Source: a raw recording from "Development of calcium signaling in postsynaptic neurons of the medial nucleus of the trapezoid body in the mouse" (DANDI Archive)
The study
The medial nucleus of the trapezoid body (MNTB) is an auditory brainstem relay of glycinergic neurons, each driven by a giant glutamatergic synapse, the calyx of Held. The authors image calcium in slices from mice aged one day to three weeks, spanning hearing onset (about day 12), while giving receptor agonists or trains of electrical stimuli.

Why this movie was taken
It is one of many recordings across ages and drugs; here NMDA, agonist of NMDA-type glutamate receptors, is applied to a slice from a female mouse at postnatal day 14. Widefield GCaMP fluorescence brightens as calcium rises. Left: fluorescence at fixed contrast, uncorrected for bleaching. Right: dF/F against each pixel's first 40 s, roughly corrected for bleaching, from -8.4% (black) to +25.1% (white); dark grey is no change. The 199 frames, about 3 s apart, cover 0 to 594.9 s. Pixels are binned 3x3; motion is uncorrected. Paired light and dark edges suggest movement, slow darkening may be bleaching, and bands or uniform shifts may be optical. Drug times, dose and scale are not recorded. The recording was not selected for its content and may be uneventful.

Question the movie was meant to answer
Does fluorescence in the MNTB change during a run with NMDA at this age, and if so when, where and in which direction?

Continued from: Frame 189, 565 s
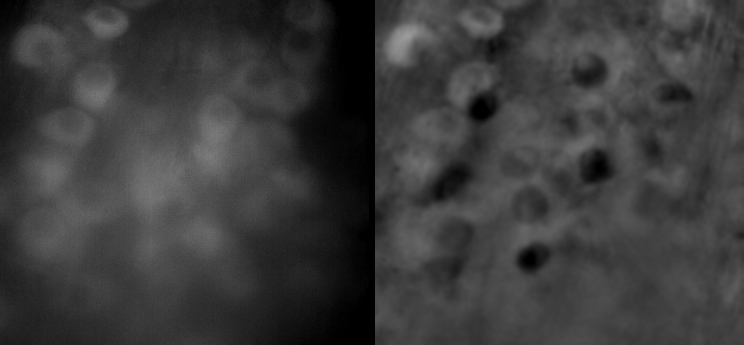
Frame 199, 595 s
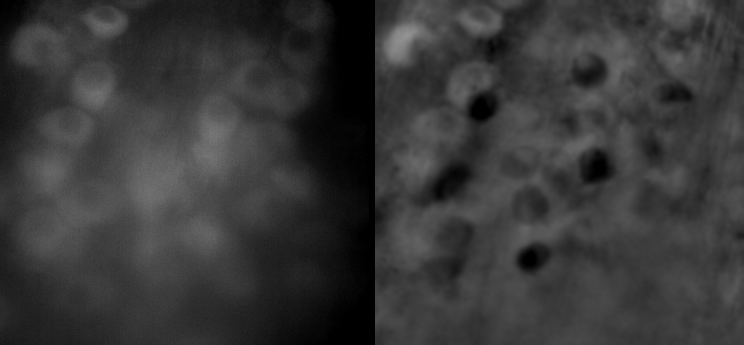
The MNTB neurons end the recording near baseline, with no new calcium event over these last 30 s. Somata, neuropil and cell-sparse tissue flicker together and finish very slightly dimmer, too small and too evenly shared a change to show calcium clearance. The upper-corner neuron's raised cytoplasmic rim and the dark patches on the displaced or defocused somata keep their shapes to the end.

Across the run, after a few isolated single-cell transients, the population made one slow calcium rise from about 156 s. Most cell bodies stood out most clearly near 200 to 220 s, while the diffuse signal around them peaked at about 250 s, and both then declined without a plateau. Somata in the centre and at the flanks reached similar levels; only the upper-corner cell clearly exceeded them. This fits a transient NMDA-receptor drive at P14, with clearance overtaking entry as the agonist washed out or receptors inactivated. Without a recorded drug time, NMDA as the cause remains an inference. The shared haze and the shift in focus also leave the response size and the completeness of recovery uncertain, especially in cells whose outlines changed.

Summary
MNTB principal neurons are normally driven by calyx glutamate. Here bath NMDA should open their NMDA receptors directly, most effectively once depolarization lifts magnesium block, while pumps, exchangers and mitochondria clear the calcium that enters. For about 150 s these neurons showed no shared rise. Three places brightened briefly and separately between 30 and about 100 s, probably single-cell calcium transients, and the brightest central soma rose alone from about 120 s. From about 156 s many somata filled in, with onsets spread over some 25 s; by 189 s several stood roughly ten percent above baseline. Most stood out most clearly near 200 to 220 s. The haze around them kept rising to about 15% at 250 s, then declined continuously toward baseline by 595 s, without a plateau or second rise. By 306 s several somata kept only about a quarter or less of their peak contrast. This fits transient NMDA-receptor entry overtaken by clearance. However, the slice drifted steadily throughout, by about a quarter of a soma's width, and from about 250 s a different depth came into focus, so refocusing exaggerates the loss of contrast.

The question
The movie answers partly. Fluorescence does change, upward: it begins near 156 s, is convincing by 171 to 189 s, peaks at about 200 to 220 s in most cell bodies and at about 250 s in the haze, and mostly recovers. The 189 s frame is the best evidence, because the large round soma below the centre, the uppermost soma and the flank neurons brighten as whole cell bodies. Responses are scattered across the group and of similar size; only the upper-corner cell clearly exceeds the rest. The dark patches at 361, 478 and 595 s mark cells that moved or lost focus, so they do not show calcium falling. Two other P14 NMDA recordings and an AMPA recording from the same mouse also begin to rise near 150 to 160 s, which fits a shared drug schedule. Drug entry is therefore the probable cause, but the AMPA run's similar field-wide rise means this time course alone does not prove an NMDA-receptor mechanism. True amplitude and recovery stay uncertain.

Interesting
1. Neighbouring neurons responded unequally: at 189 s the large round soma filled in, while the small bright soma beside it rose less than its surroundings. This could reflect receptor number, resting calcium or indicator range, or loss of focus in a compact bright cell. I am moderately sure of the difference, but not of its cause. Ratiometric imaging with NMDA-current recordings from the same cells would test it.

2. Single neurons brightened before the population did. The neuron beside the darker tissue jumped within one frame near 30 s and faded over half a minute, and the brightest central soma peaked at about 150 s, just as its neighbours started. I am fairly confident that the first is a calcium event. Recordings without agonist, and with synaptic and sodium channels blocked, would show whether such events are spontaneous, synaptic or due to injury.

3. The tissue shifted in focus during and after the calcium rise, exposing ring-like somata with dim, probably nuclear, centres. NMDA-driven swelling might contribute. I am confident of the shift but doubt that swelling dominates, since the sideways drift began before the response and did not quicken with it. Volumetric imaging with a calcium-insensitive marker, with vehicle and NMDA-receptor-blocker controls, would test it.

